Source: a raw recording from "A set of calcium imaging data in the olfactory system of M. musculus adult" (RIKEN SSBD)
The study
In vivo two-photon GCaMP imaging of sensory neurons, their axon terminals in glomeruli, and mitral/tufted (M/T) cells, comparing activity under different nasal airflows and odors at several dilutions.

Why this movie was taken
It is one of many recordings in an odor-mixture concentration series made under continuous or periodic airflow. It shows the olfactory bulb of a living mouse, M/T cells (dendrites in glomeruli, inferred); GCaMP variant not recorded. From the file label, the odor is valeraldehyde + amyl acetate at 1:100000 (proportions unknown), with continuous airflow instead of sniff pulses; the odor itself may be pulsed. Both panels show the same 509 x 24 µm strip, 0.66 µm per displayed pixel. Top: gray fluorescence, lightly smoothed. Bottom: dF/F against the 41-46 s mean, blurred by 4 µm: black no change, red +30%, yellow +80%, white +150% or more, blue -25%, cyan -50%. The 188 frames, 0.106 s apart, each average 3 scans and cover 41.0-60.8 s of a 315 s recording. Stimulus times were not recorded; the first of six presentations is inferred, from other trials, to start at about 48 s. No motion or bleaching correction; detector offset not subtracted. The recording was not selected for its content and may be uneventful.

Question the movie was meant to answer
Does fluorescence in this strip change around the inferred odor time under continuous airflow, and if so where, when and in which direction?

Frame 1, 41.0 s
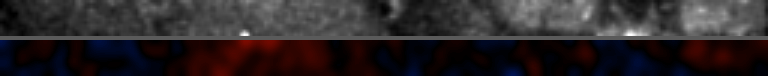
Mitral and tufted cells are the olfactory bulb's output neurons. Each sends its apical dendrite into one glomerulus, where axons of sensory neurons sharing one odorant receptor release glutamate onto it. Periglomerular and short-axon cells regulate that exchange within and between glomeruli, and granule cells inhibit the lateral dendrites deeper down, so an odor can excite some glomeruli and suppress others. GCaMP brightens as calcium enters through voltage-gated channels and glutamate receptors, so it follows spiking and synaptic drive with a lag. Sniffing normally packages odor into pulses, and airflow itself can excite sensory neurons mechanically (PMC13116878). Steady flow removes much of that rhythm, testing how the network handles a dilute valeraldehyde and amyl acetate mixture without it.

The cells are now in their pre-odor state, about 7 s before the inferred onset. Brighter patches of neuropil separated by dim gaps are probably glomerular dendritic tufts, though resting brightness also depends on expression. One stretch about 100 µm long, roughly a glomerulus wide, sits only about 5-8% above its 41–46 s mean, reaching 15% at its brightest point, and a smaller bright patch at one end is up by about 3%. Because the detector offset is left in, true fractional changes are larger than these values. The rise could be spontaneous, locally shared activity, but a slight focus shift could mimic it. Elsewhere, weak, mixed deviations look like noise.

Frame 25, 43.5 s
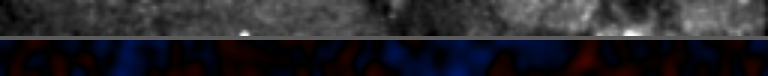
The output-neuron dendrites are still at rest, with local calcium levels wandering around baseline rather than building toward a response. The 100 µm stretch that was raised at 41.0 s fell back within about 0.4 s, and it rose weakly again near 42.7 s as part of a broader, patchy increase. A dimmer neighbouring domain, about 60 µm wide, rose on its own near 41.8 s, then dipped slightly below its mean from about 43.1 s and remains low in places now.

Because these domains change at different times, a shift in overall brightness is an unlikely cause. Mitral and tufted cells sharing a glomerulus are known to be coupled by gap junctions and glutamate spillover, so brief spontaneous bursts could light a tuft as a unit, and this is my guess here. Such small, short-lived changes could still be noise or brief tissue movement, and the dip need not mean inhibition. The quick fall at 41.0 s makes slow focus drift less likely.

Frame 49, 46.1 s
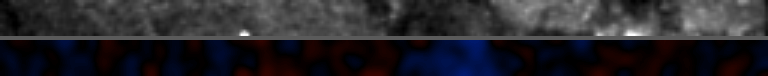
The output-neuron dendrites remain at rest about 2 s before the inferred odor, but the broad moderately bright domain has produced one brief event of its own. At 45.4 s its calcium rose by about 7% on average, 11% in the middle and up to 18% locally, then was back near its mean within about 0.2 s, while the neighbouring tufts did not follow. It covers the same neuropil that was raised at 41.0 s, so its output cells may share weak spontaneous or airflow-driven excitation, although a single frame at this size cannot exclude noise or slight tissue movement.

Other domains wander independently. The end tuft dipped by about 6% at 44.0 s, recovered by 44.3 s and moved between slightly high and slightly low. The bright tuft between that one and the dim domain dipped by about 5% at 45.7 s. The dim 60 µm domain was weakly raised at 45.7 s and is now about 6% below its mean. Such quick reversals argue against steady inhibition there; detection noise or small pulsation- or breathing-related movement seems at least as likely, especially in dim tissue. Later responses must outlast these fluctuations.

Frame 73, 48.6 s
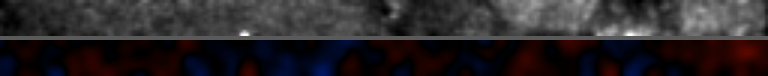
The output-neuron dendrites show no clear odor response by about 0.6 s after the inferred onset. Calcium in the dim domain was about 5% low at 46.5 s, wavered around its mean, rose by about 6-7% at 47.5 and 47.8 s, and then returned near the mean. From 47.2 to 47.5 s most of the strip rose weakly together, by about 3-4%, and at 48.0 s the broad domain and the bright tuft beyond the dim one rose again by about 7-8%. Both increases faded within about 0.4 s and began before or at the inferred odor time. Such brief, shared rises could be common synaptic drive or small tissue movement, and these frames cannot separate them.

The end tuft rose by about 11% at 47.2 s, dipped at 48.2 s, and reached about 10% at 48.4–48.5 s before easing to about 5% now. This is no larger than its earlier swing and is already fading, so it does not look like the start of a response. Odor delivery, receptor transduction and GCaMP's rise all add delay, and the onset itself is inferred, so the silence does not yet mean these glomeruli are insensitive to the mixture.

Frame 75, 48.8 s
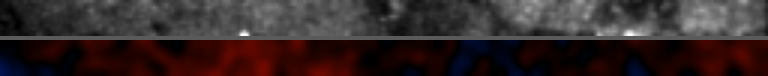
Calcium may be starting to rise in the output-neuron dendrites of the broad, moderately bright neuropil, about 0.8 s after the inferred odor onset. Over roughly 180 µm, this region went from about its mean at 48.6 s to barely raised at 48.7 s, and is now coherently up by about 5–7%, reaching 11% in its middle. If the mixture is responsible, sensory axons there are probably releasing glutamate, and the dendrites' spikes and synaptic currents are letting calcium in. The span is very wide for one mouse glomerulus, whose median effective diameter is about 78 µm (PMC12686850), so it may include neighbouring ones.

The rise stops at the dark gap beside this domain, while the bright tuft beyond stays near baseline, which argues against a uniform brightness change. Landmarks hold their place, although a small focus shift remains possible. The rise matches the one at 45.4 s in size and place, so it must persist or grow to count as a response.

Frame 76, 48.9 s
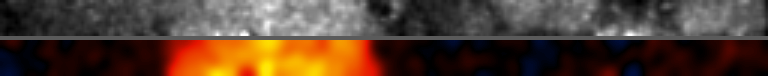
The mitral and tufted dendrites of one domain have abruptly switched on. Within one 0.1 s frame, calcium over about 140 µm jumps from about 7% to 54% above its mean on average, about 30% near its edge and 75–80% in its core, far beyond any earlier fluctuation. The timing, about 0.9 s after the inferred onset, fits odor-driven glutamate release from sensory axons. So steep and synchronous a rise suggests a burst of spikes across the tuft, probably amplified by glutamate spillover and electrical coupling.

The sharp edges suggest a glomerular boundary. The domain is nearly twice the median mouse glomerular diameter of about 78 µm (PMC12686850), so it is either unusually large or holds two adjoining glomeruli; its two halves rise in the same frame, so if there are two they share their timing. Beyond both edges, including the bright tufts past the dark gap, neuropil stays near its mean, which makes tissue movement or a general brightness change very unlikely. The outer part of the weaker 48.8 s rise has not joined. No clear suppression appears elsewhere.

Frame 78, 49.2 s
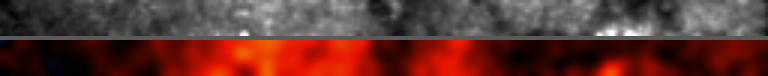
The odor-timed activity is now spreading to other domains while the first one drops off quickly. The 140 µm domain holds about 52% above its mean at 49.0 s, then falls to about 30%. Meanwhile the dim 60 µm domain past the dark gap climbs to about 16% at 49.0 s and 22% now. Because the gap between them stays much weaker, this looks like a second glomerulus joining one or two frames later, probably with weaker or slower sensory input, rather than calcium spreading through the tissue.

A bright spot about 15 µm across, between the two bright tufts, also rises by perhaps 45% at its peak, with a weaker increase of about 15% in the bright structure beside it; this could be a tufted-cell body, a thick dendrite or the edge of another responding tuft. The end tuft is raised by about 10%, at the top of its resting range.

The first domain's fall could mean that its burst ended, perhaps cut short by periglomerular inhibition. However, inhibition cannot clear calcium already bound to GCaMP, and losing nearly half the signal in one frame requires a fast indicator. Tissue landmarks shift by less than about 0.3 µm, so sideways movement does not explain it, though a small focus change is harder to exclude.

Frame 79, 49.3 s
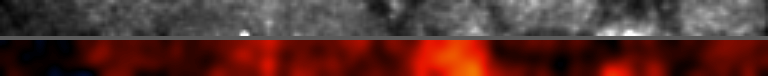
The two responding domains are now going opposite ways: the dendrites that fired first are returning toward rest as calcium in the second domain climbs. The 140 µm domain drops from about 30% to 13% above its mean, leaving a slightly stronger strip in its middle, so its response has lasted only about 0.4 s. The 60 µm domain past the gap meanwhile reaches about 35%, locally nearly 50%, its highest so far.

A third patch has also joined. On the first domain's other flank, about 45 µm of neuropil that stayed flat when the first domain fired is now up by about 10%, several times its usual fluctuation. It follows the first domain by a few tenths of a second, so it may be another weakly driven glomerulus rather than out-of-focus light from its neighbour, which would rise at the same moment.

These staggered, opposite changes make a simple focus shift unlikely, since that should affect neighbours together. More likely, the first glomerulus's output cells fired a brief burst and then stopped, through local inhibition or a fall in sensory drive, while the others respond later. Active suppression is not shown, because the first domain remains above its mean. The small bright spot stays raised by about 30%, which supports a real, localized response there.

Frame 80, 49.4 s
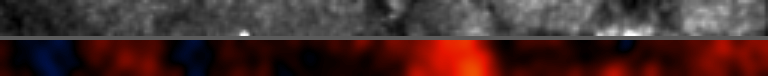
The first domain's output cells appear to have finished their burst: calcium across its 140 µm is within about 2% of the mean, about 0.5 s after the abrupt rise. The second domain is past its peak but still clearly active, easing from about 35% to 28% above its mean, with the side nearest the first domain fading more. It still ends sharply on both sides. The weakly responding flank beyond the first domain remains up by about 10%, and the end tuft has reached about 14%, above any of its pre-odor peaks, so the activity now involves several domains on different schedules.

Different receptor types probably feed these glomeruli, giving one an early, strong drive and the others later, weaker ones. Different local inhibition could produce the same contrast, and a return this fast also requires quick calcium clearance and a fast GCaMP.

Dips of only 2–4% lie at the first domain's outer edge and at the far end beyond the flank. They match pre-odor fluctuations and do not show suppression. The small bright spot has weakened to about half its peak.

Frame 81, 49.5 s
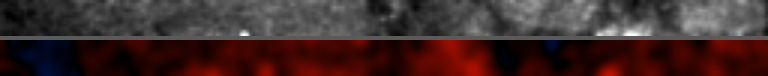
The second domain's output cells are now dropping back too, so both glomeruli that joined the odor-timed activity have responded only briefly. Calcium in the 60 µm domain falls from about 28% to 14% above its mean in one frame, and the side nearest the first domain is now the weakest. Its response has lasted about 0.4–0.5 s, much like the first, and mainly came later and weaker: measured at half-height, its rise trailed the first by about 0.2 s. Each tuft probably fired a short burst ended by local inhibition or fading sensory drive, although so steep a fall again requires a fast GCaMP.

The flank beyond the first domain is also easing, to about 4%, while the end tuft stays raised by about 9%. The first domain is weakly up again, by about 8%, much as it was one frame before its first burst; alone, this is only slightly above its resting range. The small dips at its outer edge have vanished, leaving no case for suppression there; a dip of about 3% persists at the far end, which is no more than noise.

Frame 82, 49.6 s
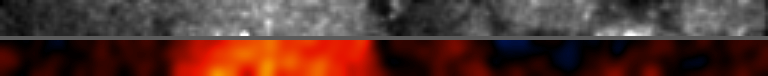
The first domain's output cells have fired together again about 0.65 s after their first burst, so my 49.4 s reading that they had finished was wrong. Calcium across the same 140 µm jumps from about 8% above its mean to about 36%, over 50% in places, in one frame, with the same sharp edges, and the resting texture brightens in place, which argues against tissue movement.

Repetition strengthens the case for a real response and suggests that the earlier fall was a pause between bursts. External tufted cells are known to burst rhythmically and help synchronize a glomerulus, so odor drive with recurrent inhibition could produce this under steady airflow. Residual breathing-linked airflow or pulsed odor could also do so. No steady rhythm at this interval was visible before the odor, so any residual airflow must have been too weak to drive these cells without it. Two bursts cannot establish a rhythm.

The second domain has declined to about 8% while the first fires, so they are not simply coactive; whether it follows again would test the apparent delay. Shallow dips in the bright tuft beyond it remain within resting fluctuations.

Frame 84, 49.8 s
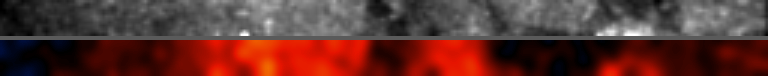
The second domain's output cells have fired again just behind the first, repeating the earlier sequence. The first domain's dendrites reach about 42% above their mean at 49.7 s, then ease to about 28%, while the 60 µm domain climbs from about 8% through 14% to 26%. Measured at half-height it lags by a little under 0.2 s, as before, with the gap between them staying much weaker.

This supports the delay I proposed at 49.2 s: both glomeruli probably receive the same recurring drive, and the second reaches threshold later because its receptors respond more weakly or slowly. Repetition in fixed order in both domains makes independent local bursting less likely and favours a shared rhythm, perhaps residual breathing-linked airflow, pulsed odor or coupled network activity. Delayed excitation or release from inhibition through interneurons could also link them.

The small bright spot rises again, by about 20% on average and 35% at its peak, suggesting that it joins each cycle, and the flank beyond the first domain is climbing again, to about 8%. Both bursts are weaker this time, so drive may be fading or inhibition building. Dips of about 2% at the far end remain noise.

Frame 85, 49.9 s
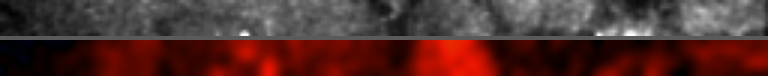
The first domain's output cells are ending their second burst while the second domain remains active, the same handover seen in the first cycle. Calcium in the 140 µm domain drops from about 28% to 13% above its mean, and its neuropil dims in place. The 60 µm domain holds near 25%, and the gap between them stays weak.

The later, weaker participants have returned as well: the 45 µm flank beyond the first domain reaches about 12%, its second peak, and the end tuft about 12%. The small bright spot has weakened to about 10%. In both cycles it started after the first domain and just before the second. The bursts therefore recur as a staggered sequence across several domains: first domain, bright spot, second domain, then flank and end tuft.

Repetition of that sequence supports a shared recurring drive reaching different glomeruli with different delays, with local inhibition probably helping to end each burst. The repeated falls remain steep for GCaMP, but tissue movement would not easily give neighbours opposite timing, and landmarks hold their place.

The dip in the bright tuft beyond the second domain is gone, so it does not support lasting suppression.

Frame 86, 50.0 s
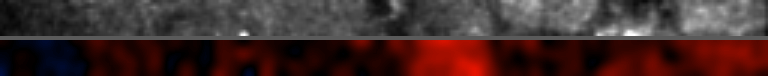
The first domain's output cells have gone quiet again about 0.4 s after their second burst began, while the second domain's stay active, so the handover seen after the first burst is now complete a second time. Calcium across the 140 µm domain has fallen from about 13% above its mean to about 4%, with the last small raised spots fading too. The 60 µm domain still holds about 21% above its mean, with sharp edges, but this burst peaked at about 26% against 35% for its first, perhaps because sensory drive has weakened or inhibition has built up.

The two bursts had similar lengths, which favours a recurring drive. If it is rhythmic at the 0.65 s interval, the first domain should fire again near 50.2–50.3 s.

The end tuft is up by about 14% and has been raised since 49.8 s, as it was late in the first cycle, so it probably takes part weakly and late. The dim far end beyond the first domain dips by only 1-3%, which is within resting noise and gives no evidence of lateral inhibition.

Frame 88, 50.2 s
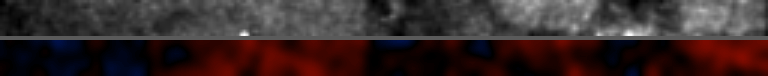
The second domain's output cells have now ended their second burst, and the first domain's may be starting a third. Calcium in the 60 µm domain falls from about 21% above its mean to 10% at 50.1 s, and is now near the mean, so its second burst lasted about 0.4 s, like its first. The first domain meanwhile goes from about 4% to 8%, coherently, and stops sharply at the dark gap.

Similar weak rises came one frame before both earlier bursts, so this probably reflects returning sensory drive or the first cells recruiting their glomerular partners. It arrives on the schedule I predicted, but only an abrupt jump would make it a burst.

The end tuft peaked at about 16% at 50.1 s and is still up by about 11%. It has stayed raised for about half a second, longer and higher than before the odor, after a similar rise late in the first cycle. Its output cells therefore probably respond too, weakly and about 0.2–0.3 s behind the first domain, although its resting activity is variable. The far end beyond the first domain is within 3% of its mean, so lateral inhibition there is not supported.

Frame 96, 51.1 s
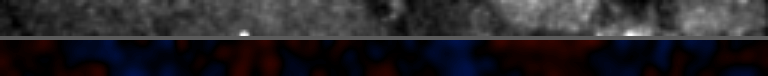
The first domain's output cells did not fire a full third burst, and both main responding glomeruli are now near rest about 3 s after the inferred onset. The weak rise across the 140 µm domain stays at about 8% at 50.3 s, about one fifth of the second burst, then fades through 4–5% to near zero by 50.8 s. The second domain does not follow. The rise came on the schedule I predicted but not at the expected size, so it may be a third cycle of drive too small to recruit the tuft. Odor may have ended, receptors may have adapted, or inhibition may have built up; with two full bursts and one weak rise, a rhythm is suggested but unproven.

The second domain stays within about 3% of its mean through this interval, and the bright structure near the small spot dips by about 3% at 50.6–50.7 s. Neither is distinguishable from resting fluctuation, so there is no clear inhibition or after-hyperpolarization yet. The end tuft rises once more, to about 12% at 50.8 s, without the first domain, so some of its activity is independent.

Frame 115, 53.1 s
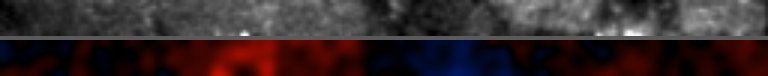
The first domain's output cells are probably becoming active again, about 3.5 s after their second burst began. Calcium across some 130 µm of this domain rises from about 1% at 52.7 s to 8% at 52.9 s and 10% now, reaching about 15% in a core where the resting texture also brightens. The rise ends at the same dark gap as the earlier bursts, which favours renewed glomerular drive over tissue movement. It is slightly larger than the rises at 45.4 and 48.8 s; the latter led into a burst, while the one at 50.2 s faded. Lingering or renewed odor, recovery from inhibition, or spontaneous activity could explain it.

The second domain fell about 5–10% below its mean from 52.0 s, lowest at 52.1 s, but it recovered at 52.8–52.9 s, rising to about 4% above its mean just as the first domain's rise began, and is now about 4% low again. The dip is deeper than any before the odor, though it has not yet been continuous for longer than those. Inhibition or reduced spontaneous firing is possible, as are noise and slow focus drift in dim tissue.

The end tuft was up by about 9% at 52.5–52.7 s and has eased, within its usual range.

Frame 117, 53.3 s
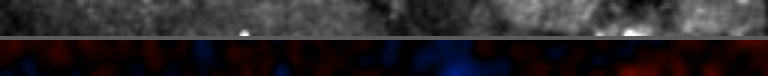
The first domain's output cells did not build to another burst. Calcium falls from about 10% above its mean to 5% at 53.2 s and 1% now, and the core falls with it, from about 15% through 8% to 2%. This corrects my 53.1 s reading of probable renewed activity: like the rise at 50.2 s, it faded without an abrupt jump. It may have been a weak synaptic drive that failed to recruit the whole tuft, or a spontaneous fluctuation like the brief one at 45.4 s.

The second domain stays about 4–5% below its mean in all three frames, regardless of the first domain's fall. Because neighbouring tufts stay near or slightly above their means, general bleaching is an unlikely cause. Lingering inhibition or reduced tonic sensory input could lower resting calcium there, but the drop is shallow, it was interrupted at 52.8–52.9 s, and local focus drift remains possible. The slight rise near the small bright spot is within its resting range.

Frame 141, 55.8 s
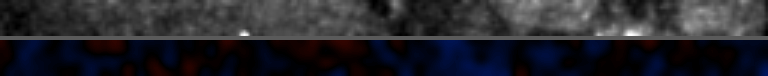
The second domain's output cells remain in a low-calcium state, while the first domain's are at rest. The 60 µm domain stays about 3–8% below its mean in every frame, with patches at 10–13% in its middle and on the side farther from the first domain. The low state has now been unbroken for about 2.8 s, since the brief recovery at 52.8–52.9 s, while this domain never stayed below its mean for more than about 1 s before the odor; noise or brief movement is therefore an unlikely cause. Sustained inhibition, presynaptic damping of sensory terminals or less spontaneous firing could follow its bursts, but slow focus drift cannot be excluded.

At 54.1 s most of the strip dips by about 2%, too briefly and broadly to suggest glomerular inhibition. At 54.5 s the first domain is up by only about 4%, within its resting range and well below its rises at 50.2 and 53.1 s, so it does not count as renewed drive. The second domain being low at that moment does not show that the first inhibits it.

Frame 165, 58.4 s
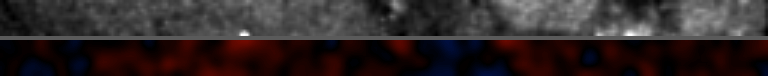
The second domain's output cells kept their low calcium until about 57.1 s and have since drifted back close to their mean, while activity elsewhere wanders without a burst. The 60 µm domain was mostly 2–8% low from 55.9 s, touched about 3% above its mean at 57.2 s, returned to about 2–4% low through 58.0 s, and has hovered within 2% of its mean since then. This may be the start of recovery, or just the general upward drift reaching it.

From 57.5 s the neuropil on the first domain's side of the gap is raised by only about 3%, and the bright tuft beyond the second domain rises by about 7% at 57.6 s. The whole strip averages about 2% high, so this resembles slow shared drive or a small focus change more than a glomerular response. The second domain did not follow it at 57.5–57.7 s, which is compatible with a local cause such as lasting inhibition or less spontaneous firing, though uneven focus drift remains possible.

The end tuft dips by about 8% at 56.8 s, reaches about 12% at 58.0 s and subsides by 58.4 s, a swing similar in size to those before the odor.

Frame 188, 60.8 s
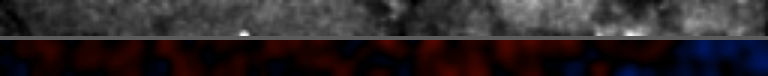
The second domain's output cells kept lower calcium until about 60.5 s and then rose above their mean in the last two frames. The partial recovery I noted at 58.4 s did not hold: the 60 µm domain returned to about 7% below its mean at 58.8 s, eased at 59.2 s, then stayed roughly 3–9% low before reaching about 2% and then 4% above it now. Two frames cannot separate recovery from inhibition or renewed tonic drive from a fluctuation, since this domain also reversed within 0.4 s before the odor. If the rise persists, bleaching or one-way focus drift would be unlikely causes.

The broad upward drift had gone by about 59.0 s, and the first domain never burst again. The end tuft is about 4% low, within its resting range.

Overall, the movie's clear change is two brief excitatory bursts in each of two neighbouring domains, about 1–2 s after the inferred onset, with weaker, later increases in the small bright spot, the first domain's outer flank and the end tuft. Suppression in the second domain afterward is shallow, intermittent and unproven, and with one presentation, the odor link in this movie rests on timing.

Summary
Mitral and tufted cells collect odor signals in glomeruli, where sensory axons excite their dendritic tufts and local interneurons limit that drive. GCaMP reports the resulting calcium with a lag. From 41 to about 48.7 s, calcium wandered briefly and locally around baseline, by less than about 12% in any domain's average. At 48.9 s, about 0.9 s after the inferred odor onset, a sharply bounded domain about 140 µm wide, perhaps one large or two adjoining glomeruli, jumped to 54% above its mean. A neighbouring 60 µm domain followed about 0.2 s later at half-height, peaking at 35%. Each burst lasted about 0.4-0.5 s. The first domain fired again at 49.6 s (peak 42%) and the second followed by 49.8 s (26%). A small bright spot, a 45 µm flank of the first domain and the end tuft rose more weakly in each cycle. The two main domains were near rest by 50.2-51.1 s. The first domain rose weakly, without a burst, near 50.2-50.3 s (8%) and 53.1 s (10%). The second domain stayed mostly 3-9% below its mean from about 52.0 to 60.5 s, with brief returns at 52.8, 57.2 and 58.1-58.4 s, then rose slightly above it in the last two frames.

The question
Yes for a rise: calcium increases clearly around the inferred odor time, in the 140 µm domain at 48.9-49.3 and 49.6-49.9 s and the 60 µm domain at about 49.0-49.5 and 49.7-50.1 s, with smaller, later increases in three other places. The main rise is more than seven times the largest pre-odor fluctuation in that domain, while the bright tuft beyond the second domain stays near its mean. A decrease is uncertain: the second domain's later low state is shallow and could be slow focus drift. Two sister recordings of the same strip, one with continuous and one with periodic airflow and similar odor mixtures, show the same two domains bursting in the same order within about 0.25 s of this time. That supports an odor-timed response, although stimulus times were not recorded. Before the odor, periodic airflow drives a clear rhythm near 1.6 Hz that is absent here. The first domain's peak is similar with periodic airflow, but the second's is larger (about 50%) and a third burst follows. With one recording each, these differences are only suggestive of an airflow effect.

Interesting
1. The first domain burst twice, 0.65 s apart, despite steady airflow, with a weak third rise on the same schedule. The other continuous recording gives 0.63 s and the periodic one 0.65 s. Such agreement favours an external pace, such as pulsed odor or residual cyclic airflow, over intrinsic external tufted cell bursting. My confidence in that is moderate. Recording respiration and the odor valve, then comparing the other presentations, would separate these.

2. The domains respond in a fixed sequence: first domain, bright spot about 0.12 s later, second domain about 0.2 s, flank and end tuft about 0.2-0.3 s. The second domain also lags in the sister recordings, by about 0.12-0.15 s. It may receive weaker or slower sensory input, or be linked through interneurons. I am fairly confident of the order but not the cause, since the lag is only one or two frames. Faster imaging with dilution series, single components and sensory-axon imaging would test this.

3. The second domain's calcium was mostly low for about 8 s after its bursts, while neighbours did not follow. A similar but shallower drop appears in the other continuous recording, where the end tuft fell too. This could mean lasting inhibition, presynaptic damping or reduced spontaneous firing. My confidence is low to moderate. Repeated trials with motion correction and a calcium-insensitive marker would check it; local GABA receptor blockers would then test inhibition.

